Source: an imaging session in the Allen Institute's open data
# Noradrenaline axons in motor cortex burst for the first lick and again for water, while the neuron meant to earn it falls quiet

A thirsty mouse hears a tone, and a water spout starts to step towards it. The spout is driven by the brightness of one neuron in the mouse's motor cortex. Running among that neuron's neighbours are axons from the locus coeruleus, the brainstem nucleus that supplies the cortex with noradrenaline. In this session the neurons and the axons were watched together, so a possible teaching signal can be set beside the cell it would have to teach.

They kept different schedules. The axons gave no burst at the tone. They burst when the tongue first reached the spout and again when water came, and over a third of the surrounding neurons rose with them. The controlling neuron belonged to a group that did the opposite: it fired sporadically throughout the wait and grew quiet once licking began. Its activity showed no lasting increase. The mouse still succeeded on 88% of trials, largely because the apparatus counted measurement noise as activity.

## The circuit and the experiment

Layer 2/3 of motor cortex is a network of interconnected excitatory and inhibitory neurons. It receives touch and other sensory input and drives the deeper layers that send commands to the brainstem and spinal cord. Noradrenaline is known to be able to reshape this cortex. In rats, pairing lever presses with brief 10 Hz stimulation of the locus coeruleus enlarges the cortical map of the muscles used (Tseng and colleagues, Journal of Neuroscience, 2024).

A brain-computer interface makes learning unusually well defined, because the experimenter chooses which cell matters. In published work on this task, mice on average doubled the activity of that "conditioned neuron" within about 40 trials, while most other cells changed little (Daie and colleagues, bioRxiv preprint, 2026).

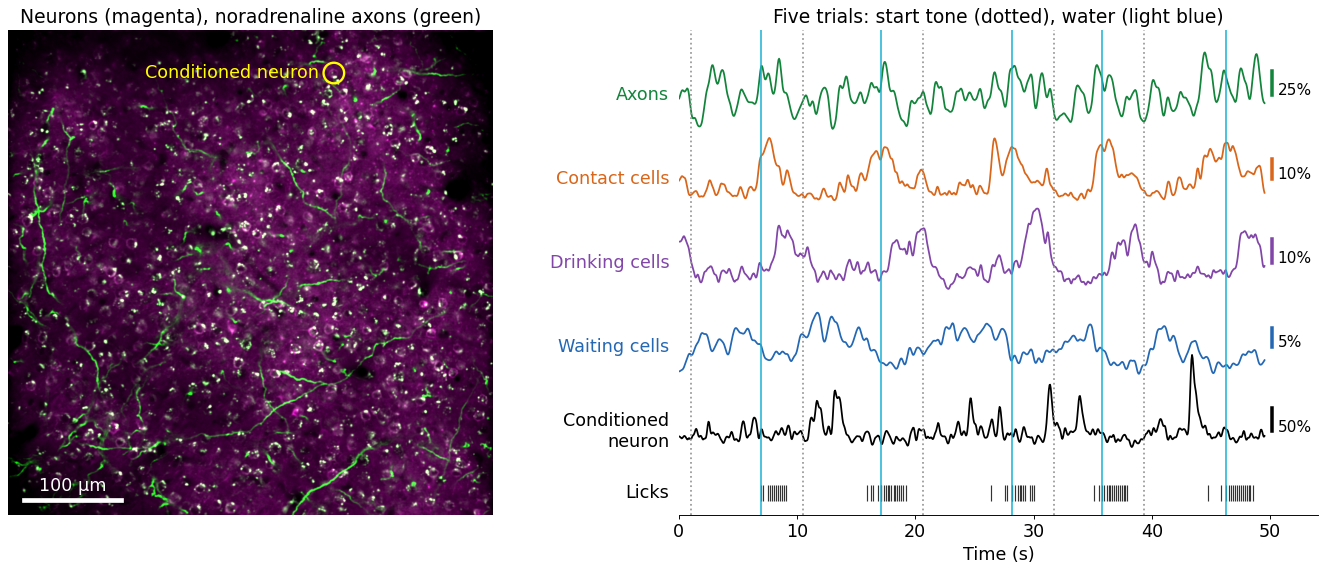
The picture shows the half-millimetre square of primary motor cortex studied here, 197 µm deep in a six-month-old female mouse, beside five consecutive trials. A red calcium indicator reported the activity of 240 neurons, presumably mostly excitatory. A green indicator, delivered to noradrenaline cells by a virus aimed at the locus coeruleus, lit up their axons, which were sampled at scattered points. The white specks are fluorescent granules. They should not respond to activity, so they show what brain movement and blood flow alone do to the light.

On each trial, the spout advanced in nine steps, which came faster the further the conditioned neuron's brightness exceeded a threshold. If it arrived within ten seconds, the next lick released water. The mouse completed 134 trials in 25 minutes and was rewarded on 118. At about trial 19 the gain was roughly halved, so that the same brightness moved the spout more slowly. The mouse's earlier training is not recorded, but it succeeded from the first trial.

Response sizes below are percentage changes in fluorescence, with standard errors across trials. All measurements come from this one session in one mouse.

## The axons skip the tone and burst twice at the spout

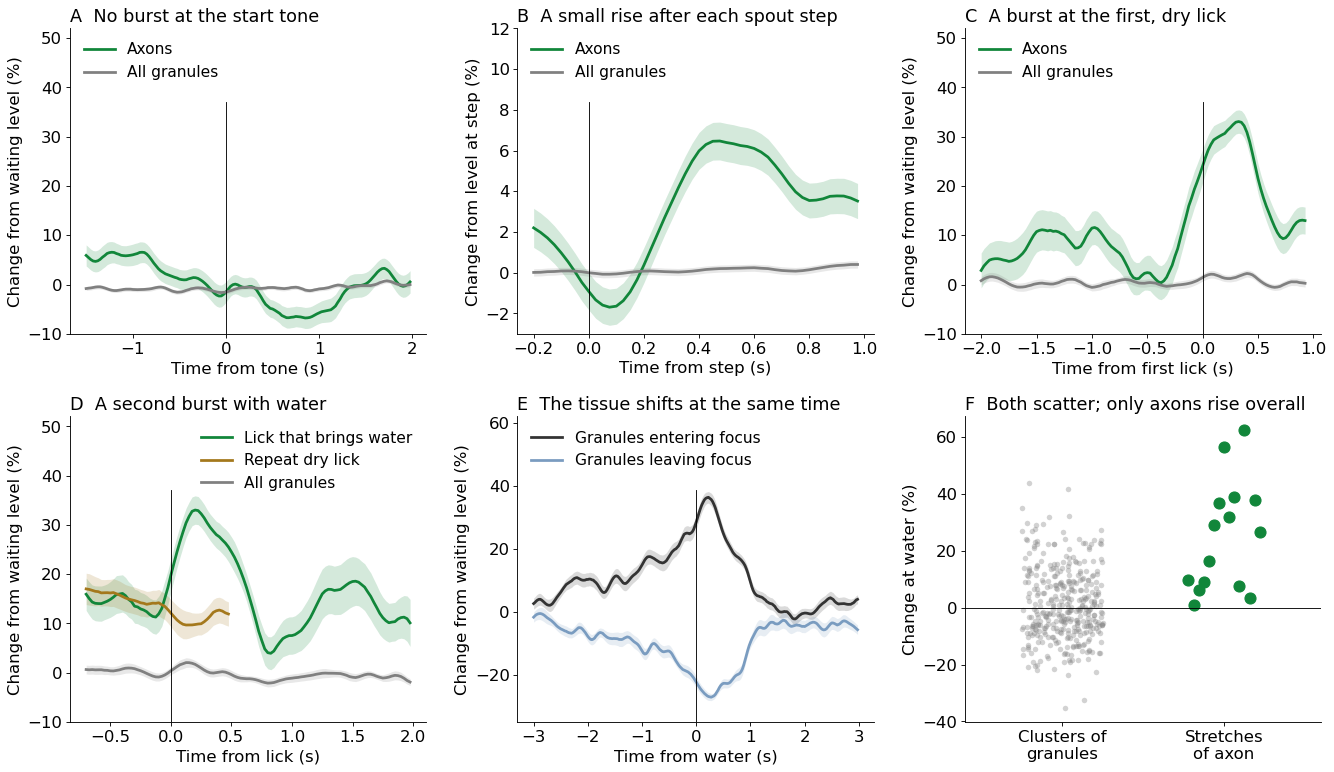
The noradrenaline axons gave no burst at the start tone (panel A). Already fading after the previous drink, they dimmed by 4% and reached their lowest level about a second later. They then climbed by about 10% as the spout approached. Its steps were followed by small rises of 6 ± 1%, peaking half a second later (panel B).

Their large response came at the spout. In the half second after water, they were 26 ± 1% brighter than during the early wait, and they exceeded that waiting level on more than 90 of the 97 rewarded trials with a long wait. The granules, taken together, changed by about 1%, and leakage of light from the red neurons was far too small to account for the rise.

The mouse often reached the spout with its tongue a step or two before it would pay out, and this split the response in two. On 32 trials the first lick came more than a second before water. The axons rose by 19 ± 3% at that dry lick, starting about 0.3 seconds before contact. They rose about as much, 25 ± 9%, on nine trials when water never came (panel C pools the two). When water did follow, they burst again by 16 ± 3%, peaking 0.2 seconds after the valve opened (panel D). Both events usually came just after a step of the spout, but both bursts remained when the steps were allowed for.

The bursts do not simply count licks. Repeated dry licks added nothing (−4 ± 3%). And one to two seconds into drinking, with the tongue still working fast, the axons had already lost about two thirds of their rise.

The missing tone response is notable. In a task where a cue tells mice to lick at once, 240 of 241 locus coeruleus neurons fired to the cue ("Topographic structure and function of locus coeruleus noradrenaline neurons", Nature, 2026). Here the tone, which may have been faint, announces only a wait of several seconds. A plausible reading is that these cells respond to the moment for action, whichever event marks it, and then to the outcome. The second burst could reflect the water, the click of the valve or the switch to drinking.

## The burst persists across trials and stands out from brain movement

Locus coeruleus axons in cortex are known to signal mismatches between expected and actual sensory feedback ("The locus coeruleus broadcasts prediction errors across the cortex to promote sensorimotor plasticity", eLife, 2023). This session showed little sign of surprise. The water burst did not fade over the session, and if anything grew slightly. It did not reliably increase after a long wait or a failed trial. When the gain was halved, the axons gave no extra signal at the time when the spout used to arrive. These are weak negatives, because single bursts were measured noisily and the mouse could probably hear or feel the spout coming.

The brain itself moved at the moment of the burst. At water, one quarter of the granules brightened by 33% and another quarter dimmed by 26% (panel E), as expected if a shift in depth carried some into focus and others out. These changes cancelled across the field, whereas the axons rose together. Allowing for the shift still left a burst of more than 20%.

The shift does blur comparisons between axons. Fifteen measurable stretches rose by anything from 1 to 62% at water, but similar-sized clusters of granules ranged from about −20 to +27% (panel F). Sensitivity to the shift accounted for about half of the variation among stretches, and all fifteen rose at the first lick, by 16 to 48%. The burst is therefore widely shared, and whether some axons carry more of it remains open.

## The cortex separates waiting, trying and drinking

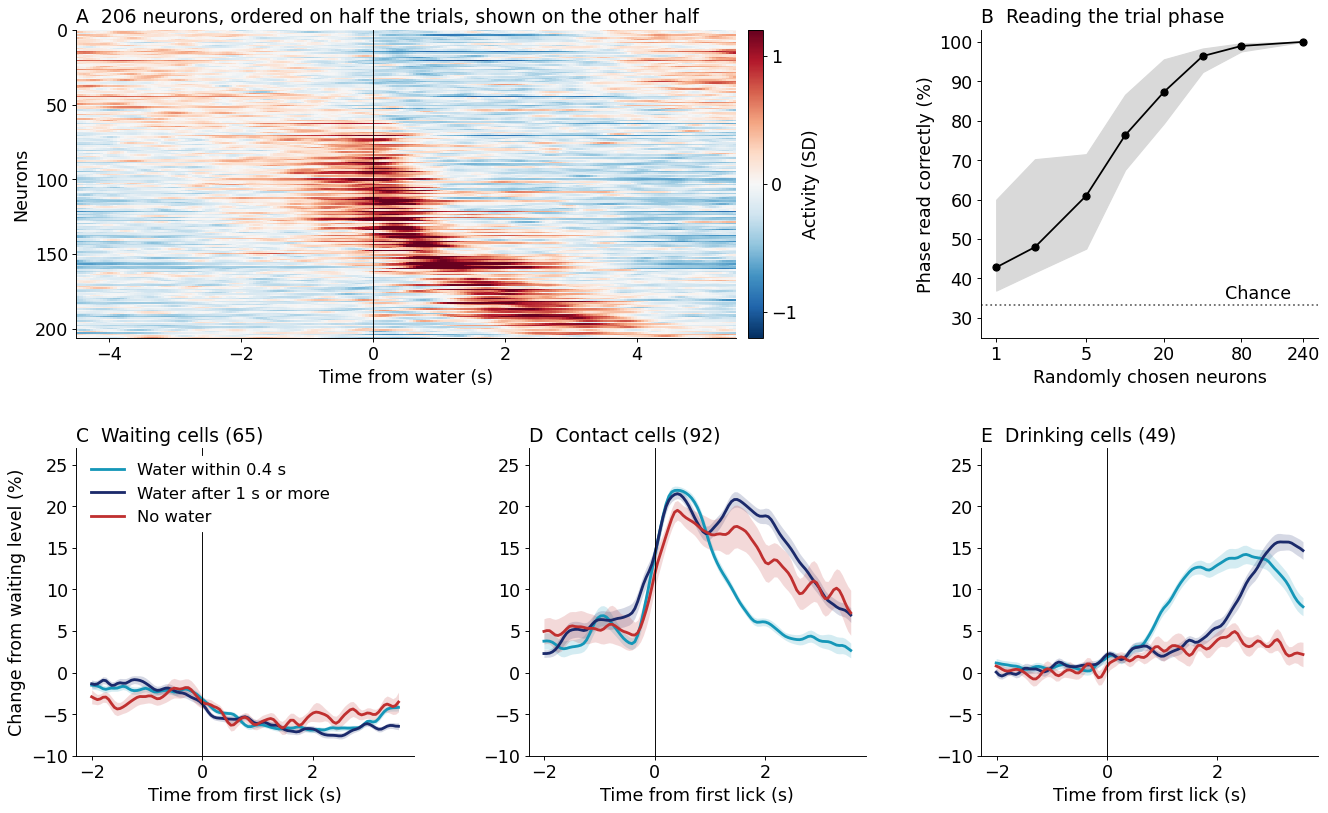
Of the 240 neurons, 206 (86%) followed the trial cycle more closely than time-shifted versions of their own activity did. Their peaks spread across the trial (panel A) and can usefully be cut into three groups.

The 65 waiting cells were most active while the spout was far away, peaking about 2.5 seconds after the tone. They fell by 4 to 6% at the first lick, whether or not it brought water (panel C). This was not a by-product of correcting for the glow of surrounding tissue, since 48 of them were significantly suppressed with no correction at all, and it outlasted the shift in depth. They began to recover as drinking ended and were nearly halfway back before the next tone. Their rise therefore looks more like release from suppression than a response to sound. Only a handful of neurons in the whole field gave a brief rise at the tone.

The 92 contact cells peaked around the moment of reward and could easily be mistaken for reward cells. Yet their response to the first lick was 19% when water came at once, 19% when it came late, and 17% when it never came (panel D). Water added a brief further rise and then ended their activity. About two seconds after the first lick they had dropped to 6% if the mouse was drinking, but stayed at 14% if it had got nothing. On failed trials they remained active past the unsignalled deadline and subsided only when the spout was withdrawn. They were thus more active during dry attempts, at about two spout contacts a second, than during drinking, at about six. The depth shift had similar timing but could account for only about a fifth of their rise.

The 49 drinking cells needed water (panel E). They rose about a second after it arrived, and waited correspondingly longer when it was late. Over the same interval after the first lick, they reached 13% with water and 4% without. Individual cells peaked from 1.0 to 3.2 seconds after delivery, spanning the drink and its aftermath.

A likely explanation is that contact cells take part in aiming at a spout that is barely in reach, or in sensing it. Once water arrives, brainstem rhythm circuits can take over the licking, and other cortical cells follow the drinking and swallowing. The waiting cells may be held down by local inhibitory neurons that the other two groups recruit. Neither inhibition nor body movement was measured, so these mechanisms are guesses.

The groups were intermingled. Neurons within 30 µm of each other had time courses no more alike than neurons over 250 µm apart (mean correlations −0.02 and 0.03).

## The sequence follows the spout and barely changes

Halving the gain shows whether the cortex runs on a clock. The spout's median travel time jumped from 3.8 to 7.3 seconds, and the contact cells' peak moved with it, from 4.1 to 7.4 seconds after the tone. Across the session, each extra second of waiting delayed the peak by 0.98 seconds. At the old arrival time, where these cells had risen by over 10%, they rose by only 3% in the first ten slow trials, not reliably more than in later ones. They evidently take their timing from the spout's approach.

Each neuron also kept its place. A cell's time course in the first half of the session matched that in the second half with a median correlation of 0.79, almost as well as alternate trials matched each other (0.81). Among contact and drinking cells, the peak moved by a median of 0.15 seconds. The clearest change was in the size of the drinking response, which grew from 11% in the first third of rewarded trials to 15–16% thereafter. This looks like a well-practised routine that the mouse brought to the session.

The code is highly redundant (panel B). On held-out trials, half a second of activity from ten random neurons identified waiting, first contact or drinking 76% of the time, against 33% by chance. Forty neurons reached 96%, and all of them together made no errors. These phases differ in how the mouse moves, and brain movement alone identified them 77% of the time. With that movement allowed for, the full population still reached 90%.

## Axons and neurons share more than the task

The axons and the cortex also fluctuated together from moment to moment. After allowing for the average effects of tone, licks, water and image movement, the axons still rose with the contact cells (correlation 0.44) and the drinking cells (0.31), and moved against the waiting cells (−0.29). Chance correlations stayed within about 0.05. The diffuse glow of the surrounding tissue hardly followed the axons (0.09), and neither did shifts in depth, which argues against a shared optical artefact.

High activity in noradrenaline axons therefore accompanied a change in which neurons were active, with some rising and others falling. The coupling peaked within about a tenth of a second of zero lag. That seems too quick for noradrenaline's slow receptors to be causing the change. More probably the locus coeruleus and motor cortex receive a common drive related to effort or arousal, including attempts to lick that never touched the spout.

## The conditioned neuron was quiet during the task and did not improve

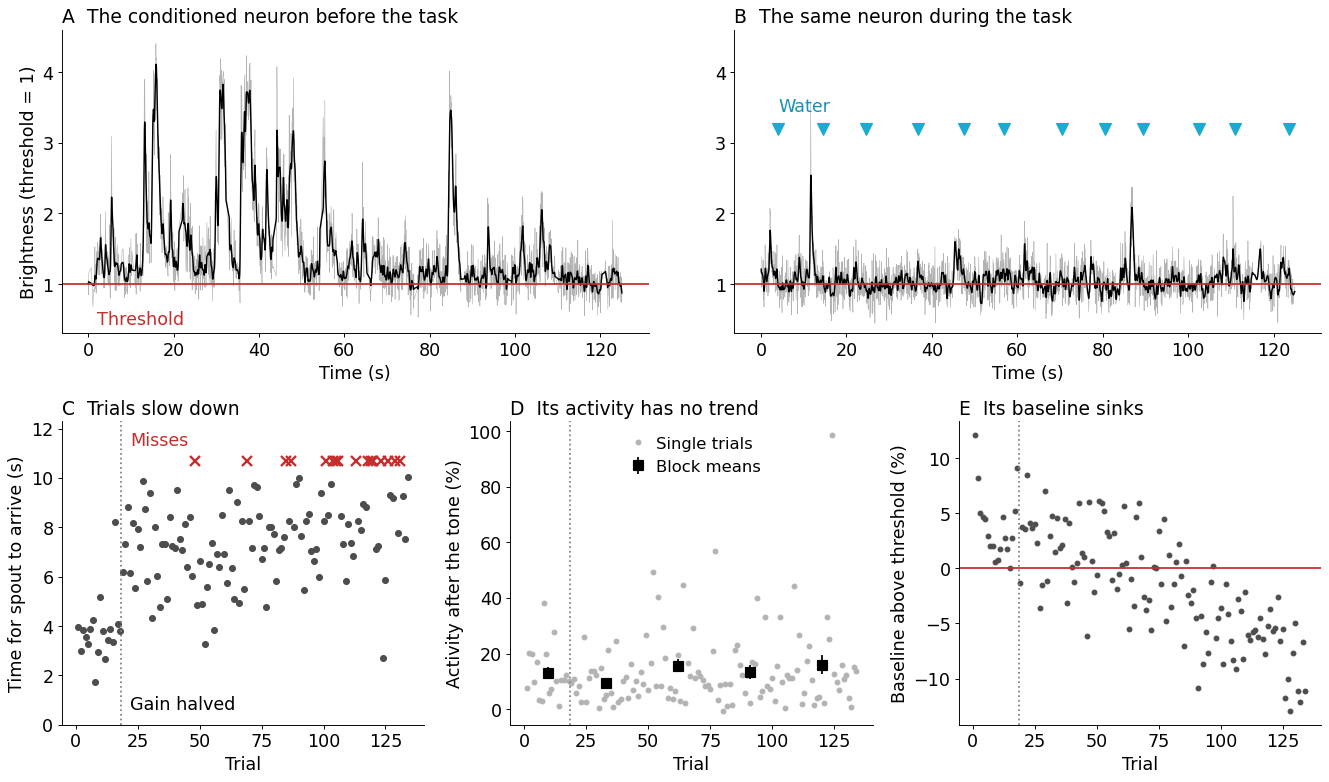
In two minutes recorded before the task, the conditioned neuron produced large, long bursts and spent 13% of the time above twice its baseline brightness (panel A). During the task it spent under 0.5% of the time there (panel B). Of 60 cells followed through both periods, it showed by far the largest drop, while 41 became more active. The task need not have caused the drop, since that share was already down to 4% in the last 70 seconds of the earlier recording. The neuron was probably chosen for being lively, and it may fire mainly in a state the working mouse seldom enters.

Within trials it behaved as a waiting cell. Its activity averaged 15% during the wait and 6% during drinking. It produced about eight detectable calcium events a minute while the spout was travelling and fewer than four at other times. As the task's rule dictates, trials with more early activity ended sooner (rank correlation −0.30).

But the neuron did not answer the harder task with more activity. In the three seconds after the tone it averaged 13% before the gain was halved and 14% afterwards. Across the slow trials it showed no trend (rank correlation 0.06; panel D), and its change ranked near the middle of the population. Successive quarters of the slow trials averaged 10, 16, 13 and 16%, an early dip and recovery that ended close to the starting level.

## Noise and fading light set much of the score

The threshold sat almost exactly on the neuron's baseline, and the measurement flickered by about a fifth of that baseline from frame to frame. A single bright frame could trigger a step. Detectable calcium events supplied only about 40% of the above-threshold signal during trials. The remainder was the size expected from noise around the baseline, though it may include single spikes too small to see. On 31 of the 118 successful trials, the spout arrived with no detectable event at all (16 to 48 with looser or stricter definitions).

Replaying the recorded brightness through the spout's rule gives 122 successes, close to the real 118. With every detectable event replaced by baseline flicker, about 115 remain. With the events kept and the flicker between them removed, only 13 do.

This free supply then shrank. The field dimmed by about 16% over the session, and the granules dimmed by 20%, which points to an optical cause such as bleaching or drifting focus. The conditioned neuron's baseline slid from about 3% above threshold to 6% below it (panel E). Failures rose from one in the first 67 trials to 15 in the last 67 (panel C). Undoing the dimming in the replay removes the late failures.

A late run of failures usually suggests a sated or tired mouse. This one still collected water promptly, a median of 0.14 seconds after it became available in the second half, against 0.12 in the first. Its axons still burst as strongly. Which late trials failed did depend on the neuron, which was about half as active on them.

## What this suggests about learning

Noradrenaline axons in this patch of cortex carried a reliable, precisely timed signal at action and at outcome. If such a signal strengthens recently active connections, it arrives at the right time for contact cells but does not single out the conditioned neuron. That neuron's events were scattered across the wait. They began a median of 3.7 seconds before water, just as randomly timed events would (3.6 seconds). In the published sessions where mice learned, most of the spout's travel came in the last second. Here only two of the nine steps did.

The axons' small rise after each step could in principle report progress sooner. But only a quarter of the steps came during one of the neuron's events, and the axons showed no reliable rise after the events themselves (3 ± 2%). Larger water bursts did not predict more activity in the neuron on the next trial.

One guess follows. A neuron that falls quiet once licking begins, in a task that mostly pays out anyway, gives the brain little reason to single it out, however dependable the noradrenaline signal. One session cannot establish this. A test would be to raise the threshold clear of the noise and compare learning when the chosen neuron is a waiting cell with learning when it is a contact cell.

